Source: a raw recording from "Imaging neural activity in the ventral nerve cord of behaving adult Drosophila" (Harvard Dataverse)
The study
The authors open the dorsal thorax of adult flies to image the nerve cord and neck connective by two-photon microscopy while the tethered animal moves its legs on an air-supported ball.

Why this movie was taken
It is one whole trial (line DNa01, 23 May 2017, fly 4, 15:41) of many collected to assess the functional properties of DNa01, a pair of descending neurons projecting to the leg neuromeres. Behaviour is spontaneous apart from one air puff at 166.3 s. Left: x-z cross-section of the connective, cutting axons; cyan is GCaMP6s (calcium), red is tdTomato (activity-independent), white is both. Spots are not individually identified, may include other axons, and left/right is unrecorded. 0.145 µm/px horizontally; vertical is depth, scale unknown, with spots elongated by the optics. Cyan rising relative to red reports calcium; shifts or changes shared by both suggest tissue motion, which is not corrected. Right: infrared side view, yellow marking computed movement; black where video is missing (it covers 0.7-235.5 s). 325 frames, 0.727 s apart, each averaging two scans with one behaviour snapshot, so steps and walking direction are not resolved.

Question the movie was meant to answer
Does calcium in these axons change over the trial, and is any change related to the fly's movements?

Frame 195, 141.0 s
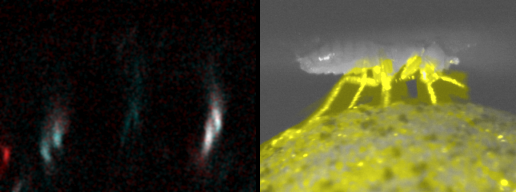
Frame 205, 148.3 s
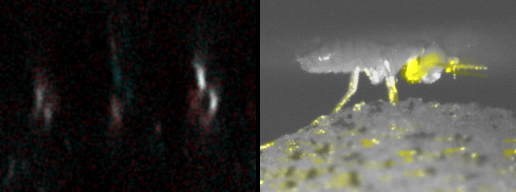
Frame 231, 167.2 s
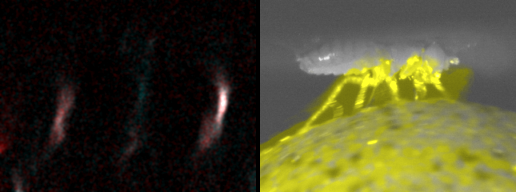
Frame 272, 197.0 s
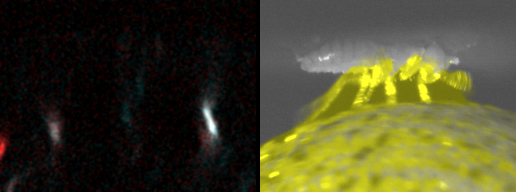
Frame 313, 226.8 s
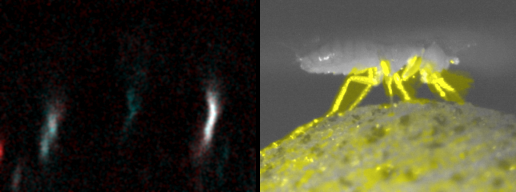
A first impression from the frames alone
The puff recruits one axon first, then both together. Seen: after a long stand at very low calcium, the neighbour-side axon is already paler at 166.5 s in a nearly straight profile. The opposite axon begins to rise about one frame later, and both are GCaMP6s-rich by 174.4 s. This is one of the clearest joint rises in the trial. Inference: the puff may trigger a one-sided onset command followed by shared walking drive, or the lead may reflect a lateralised sensory input. The same axon also led at 58.2 s without a puff, so movement onset alone may explain it.

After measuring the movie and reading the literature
One walking neuron wakes first, then its twin
When one puff of air set a standing fly walking, calcium rose in one of two lateral nerve fibres (probably a left-right pair) about one frame (0.7 s) before the other, but five unprompted starts of the same fly were also staggered, and each fibre went first in three of the six.

DNa01 is a pair of descending neurons carrying walking and steering signals from brain to leg centres. The two lateral axons are taken to be this pair, but the spots are not individually identified. What could not be tested comes first: there was one puff, from an unknown side, and turning was not measured. The cause of the order is therefore inferred.

The observation holds for that one event. After 24 frames of standing, both axons were at very low calcium. In the first moving frame (230), which includes the puff within timing error, the image-right ratio tripled, 0.15 to 0.48 (+36 sd), while the image-left stayed within noise in the main measurement (-0.7 sd) and rose by at most 0.07 in the strictest alternative. Left then rose from frame 231 and climbed faster. Right green doubled with red unchanged, at all depths, and removing saturated pixels does not alter this. The right lead is one to two frames up to half range; at 75% left is level or ahead. Averaging two scans per frame blurs the lag but cannot create a green rise in one axon alone.

A puff-specific order is not shown. Six of twelve stands ended with both axons low, a criterion set after seeing the traces. All six starts, in three movies of this one fly, were staggered: right first in three (the puff, 58.2 s here, frame 89 of 1503), left first in three (1503 frame 312; 1526 frames 19 and 247). Right led two of the five without a puff. The two 1503 starts came from unsettled resting levels and several lags are one or two frames, so single orders are less secure than the mixture. This argues against a fixed leader; it does not exclude a puff-side effect.

I favour (about 75%) ordinary onset recruitment: separate turn-related signals in each axon over a shared walking signal. The source paper reports locomotion-linked, weakly correlated DNa01 activity with each side tied to its own turn direction; later recordings and imaging agree that the right-left difference tracks rotation. In these movies the axons were not positively correlated during walking, but the negative values (-0.06 to -0.23) exceed chance in only two of four movies. My blur-based turning proxy found no relation and had no positive control, so it neither supports nor refutes turning.

What is left as new is small: the order of the pair at starts from rest. The puff start was the only one of six in which both axons passed 75% of range within about five frames, which may reflect stimulus strength or chance. Repeated puffs from known sides with measured ball rotation would decide. I found no paper on DNa01 onset order after puffs, but read passages only and saw no figures.

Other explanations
1. Puff side or lateralised sensory input sets the leader (about 13%). For: right rises in the first frame with the puff; fastest joint rise of the six. Against: right also led in 2 of 5 puff-free onsets. Untestable with one puff.
2. Fixed leader from anatomy or indicator level (about 4%). Against: left leads 3 of 6. A mild bias cannot be excluded with six events.
3. Motion, depth shift or neighbouring fibre (about 4%). For: frame 230 shifts about 20 rows and pale fibres lie beside both axons; the left rise in that frame varies with ROI size. Against: right red is steady while green doubles, at all depths; left shares the shift without a comparable rise.
4. Brightness or detection limit (about 4%). The right axon is brighter with lower noise, so its start is easier to see. Against: order also holds as a fraction of each axon's range up to 50%. For: order is lost or reversed at 75%.
Projection and averaging: the x-z section has no projection; averaging two scans and 0.727 s sampling can blur the start and make the lag anything from a fraction of a frame to about two frames, but cannot make one axon alone double in green. Different rise speeds or GCaMP6s nonlinearity could distort the lag.

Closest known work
Nearest: PMC6197219 (opened, passages). Same line and dataset; walking-linked, weakly correlated, turn-related left and right activity. Left as new: the order of the two axons at starts from rest, including one puff start, with either able to lead.
PMC12279373 (opened, passages): paired DNa01 recordings in which rotation follows the right-left firing difference; DNa01 and DNa02 hyperpolarised in a stop; DNa02 rises about 250 ms before movement. Differs: no puff-start order of the DNa01 pair seen.
PMC12778575 (opened, passages): DNa01 calcium in 10 flies, right-left difference linear with rotation. Differs: no onset order seen.
PMC9605690 (opened, passages): CO2-puff responses in other DNs (DNx01); cites DNa01 for turning.
PMC3828193 (abstract only): puff angle sets turn direction in crickets; supports the plausibility of rival 1 only.

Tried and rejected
Motion, neighbour and saturation artefacts: judged not to explain the right-axon rise. Fixed leader: 3 of 6 against. Blur-based turning proxy: no relation, within null in 4 of 4 movies for the blue channel (r 0.06-0.09); red channel up to 0.22 at some lags. No positive control, so uninformative rather than negative. Anticorrelation during walking: beyond null in 2 of 4 movies only. Middle spot as control: too noisy, both colours vary. Two averaged scans cannot be separated, so no within-frame timing. Frame 81 hit the shift-tracker limit; fixed windows give the same leader. Searches gave no DNa01 puff or onset-order paper.

